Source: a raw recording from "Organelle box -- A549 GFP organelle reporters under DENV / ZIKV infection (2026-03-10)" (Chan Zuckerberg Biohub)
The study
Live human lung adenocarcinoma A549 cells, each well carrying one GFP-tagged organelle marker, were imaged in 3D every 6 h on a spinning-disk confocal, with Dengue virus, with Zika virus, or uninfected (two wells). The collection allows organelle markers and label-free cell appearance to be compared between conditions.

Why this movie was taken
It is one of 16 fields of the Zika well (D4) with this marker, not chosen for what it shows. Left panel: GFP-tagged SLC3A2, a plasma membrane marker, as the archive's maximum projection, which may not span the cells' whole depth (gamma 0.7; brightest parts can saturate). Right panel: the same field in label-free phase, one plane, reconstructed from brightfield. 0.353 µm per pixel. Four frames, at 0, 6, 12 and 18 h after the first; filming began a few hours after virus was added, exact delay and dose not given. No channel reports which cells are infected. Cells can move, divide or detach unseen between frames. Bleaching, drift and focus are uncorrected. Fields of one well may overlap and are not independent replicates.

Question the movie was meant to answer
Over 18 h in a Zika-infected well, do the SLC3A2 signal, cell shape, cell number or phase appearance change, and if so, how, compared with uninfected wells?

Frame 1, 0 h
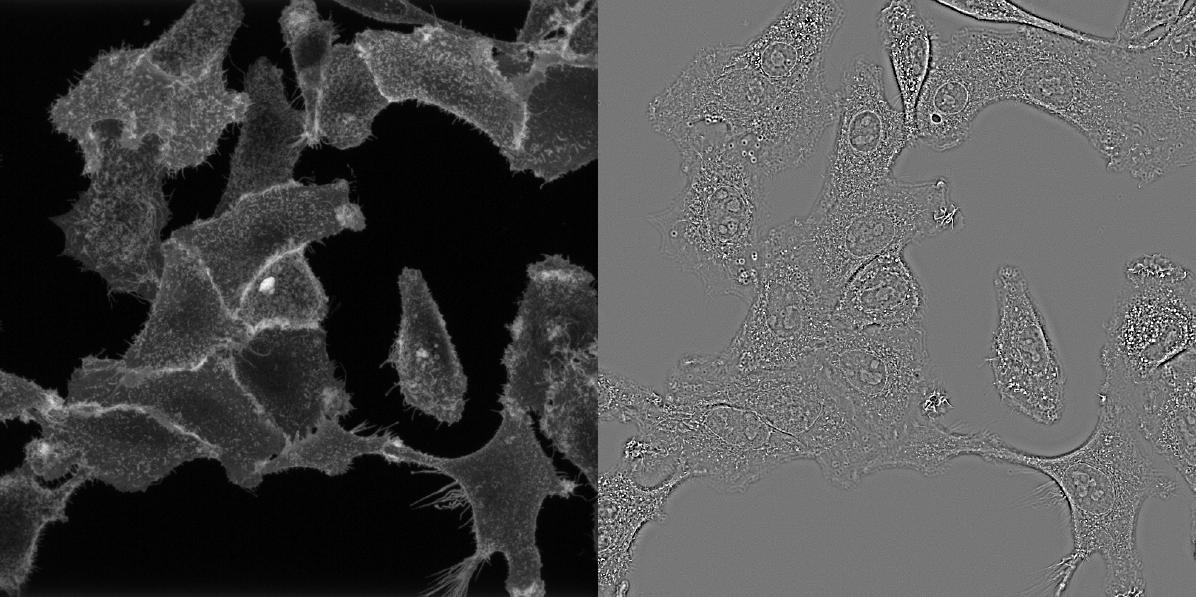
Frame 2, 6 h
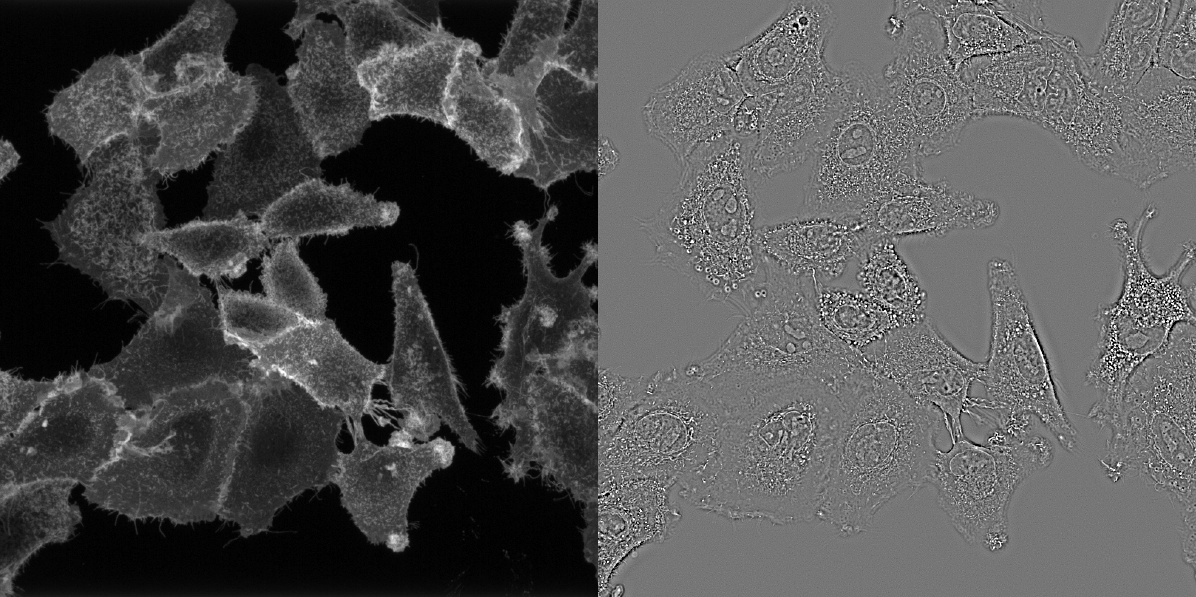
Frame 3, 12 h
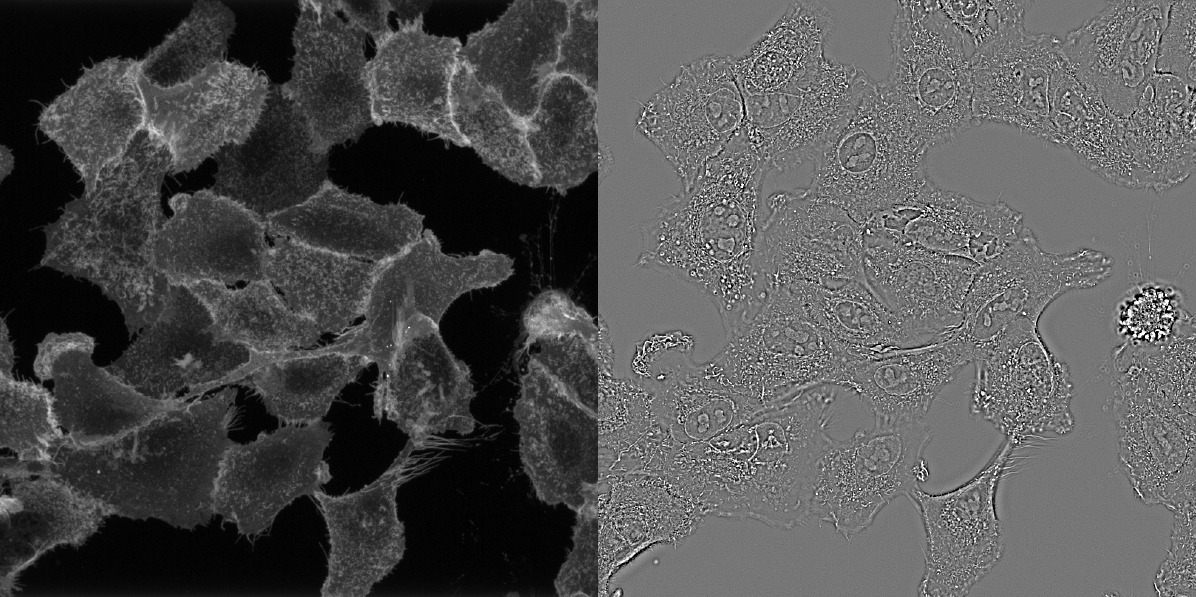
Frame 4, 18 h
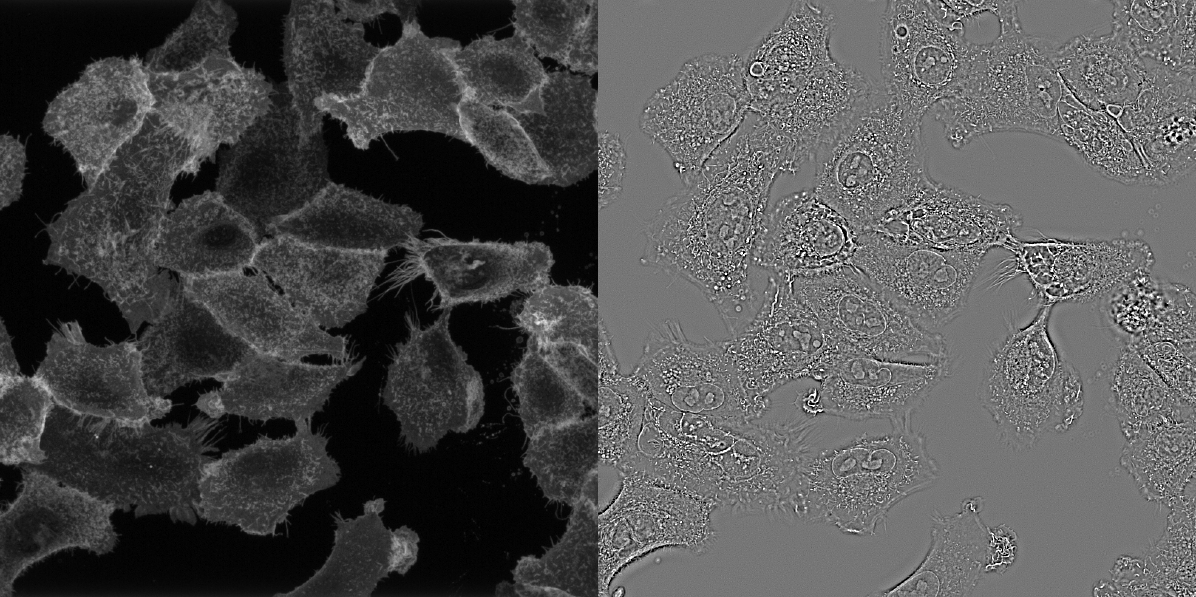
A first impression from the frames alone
A contracting cell's outline becomes beaded SLC3A2 strands, then separate hollow rings and dots. Seen: at 6 h the cell has an upward arm and a spiky side edge; at 12 h, with the cell rounded, beaded strands lie along both former outlines; at 18 h hollow rings and dots lie close to the same places, some beside a thin residual fibre. Inference: adherent membrane tubes bead and resolve into closed, substrate-bound vesicles carrying this transporter and integrin-binding protein. Migrasomes, or retraction-fibre vesicles made by rounding rather than migration, would fit, as would fragments of a dying cell. Release of this kind from a stressed cell in a virus-exposed well would be worth knowing about, but no link to virus is shown.

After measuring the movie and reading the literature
Shrinking cell leaves beaded threads, then small dots
One human lung cell in a Zika-exposed well pulled in and rounded up, leaving beaded membrane threads where its edge had been, and six hours later about 15 small membrane dots, about five of them hollow, lay along those tracks, much as already described for dying cells and for cells whose body retracts.

What was not shown comes first. No channel marks death or infection, and frames are 6 h apart without depth. A direct test of whether 12 h beads became 18 h bodies gave no better than chance along the strands (p=0.05 to 0.57). Bead-to-ring conversion is therefore not claimed.

The visible sequence is real, in one cell. It is spread and granular with arms at 6 h, rounded with a bleb-like rim at 12 h and a loose coarse mass at 18 h. At 12 h beaded SLC3A2-positive strands occupy its former arms and spiky left edge; at 18 h they have nearly vanished and separate bodies remain, two joined by a thread. Automatic detection finds 18 bodies, 14 of them within 2 px of the old strands. Even against random positions inside the cell's own former footprint they are closer (1.7 v 6.5 px, 17 bodies), with raised phase contrast as a group. Only 5 of 16 hand-picked bodies are hollow; sizes are 1.1 to 2.8 µm. Maximum projection could turn a loop into a ring, but not explain GFP and phase objects on the old strands.

The best reading is membrane left behind by a retracting and probably dying cell. The cell did not divide and looks blebby. A second cell, in ZIKV_8, goes from spread at 12 h to a plainly blebbed corpse with a similar strand fan at 18 h. Against death, GFP at the cell position hardly falls, though a neighbour may cover it. A trail left by one cell that moved away stays as thin dots for 12 h without phase contrast, so ordinary migration is a weaker fit, from one comparison.

A virus link is untested. The strand stage was seen in 1 of 5 other movies and the whole sequence in none. No matched uninfected rounding cell was counted; one uninfected cell fragments without strands but was round from the start, and an uninfected retraction also leaves beaded remnants. Remnant counts did not separate conditions.

The data have no paper. The nearest known work shows dying cells, including influenza-infected A549, leaving a 'footprint' that rounds into vesicles of about 2 µm. Toxin-rounded cells form rings on retraction fibres that end as dots, and fibre pearling is established. Only the Zika setting and this marker are left as new. It is a clear example of a known process. Annexin V, viral antigen and minute-scale filming of rounding cells in all wells would decide.

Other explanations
1. Retraction-type migrasomes from a living, stressed cell, about 25%. For: rings on retraction fibres as the body rounds, then dot-like remains, are described in toxin-treated cells. Against: blebbed body. No TSPAN4 label, so not separable by shape.
2. Classical migration migrasomes, about 4%. Against: this cell contracted in place. One migration trail in the same movie stays as 5 to 7 thin dots over 12 h with no phase contrast (3.1, 3.1, 2.9 v free 2.9). One trail only.
3. Mitotic rounding, about 3%. Against: granular beforehand, no plate, no daughters, coarse mass persists.
4. Drifting debris or out-of-focus spots, about 4%. For: phase rings without GFP occur at 6 h; 4 of 18 bodies are off the strands. Against: position test within the footprint.
5. Beaded apoptopodia, about 2%. The paper did not find them in the epithelial lines it tested; here the strands lie on former edges.

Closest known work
Nearest: PMC12528690 (opened), footprint of death. Same: adherent cells retract during apoptosis and leave membrane that rounds into substrate-bound vesicles of about 2 µm; shown in A549 infected with influenza A, 19 to 24 h (caption of Fig. 5c suggests a direct counterpart). Differs: influenza, not Zika; apoptosis verified; flat sheets first; words SLC3A2, CD98 and Zika gave no relevant passage.
PMC11538519 (opened): toxin-induced non-canonical migracytosis, rings on retraction fibres during rounding, then dots. Differs: NRK cells, toxin, Tspan4-GFP.
PMC12408842 (opened): review; pearling of retraction fibres; retractosomes of 50 to 250 nm, below this resolution.
PMC4490561 (opened): beaded apoptopodia of monocytes.
PMC12510583 (opened): virus-induced migrasomes; Zika, dengue and A549 gave no passage.
PMC8265634 (not opened, abstract): Zika and tetraspanin vesicle pathways.
Left as new: only the setting (Zika-exposed well) and the SLC3A2 label, in one cell.

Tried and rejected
Bead-to-body matching: negative, so bead-to-ring conversion is not claimed. Counting dim bodies in six movies: dominated by filopodia and dim flat cells. Remote-remnant area: also contaminated; uninfected U1_2 (1049 to 1541 px) is as high as the two Zika fields (372 to 1620 px), so no condition effect. Automatic ring finder: 0 to 3 hits per frame in all conditions, mostly 1 px edge features; it finds the visible 2.5 px ring but misses others. First strand-proximity test used hand-picked points including a duplicate; replaced by automatic detection with a footprint-matched null. Phase registration failed.

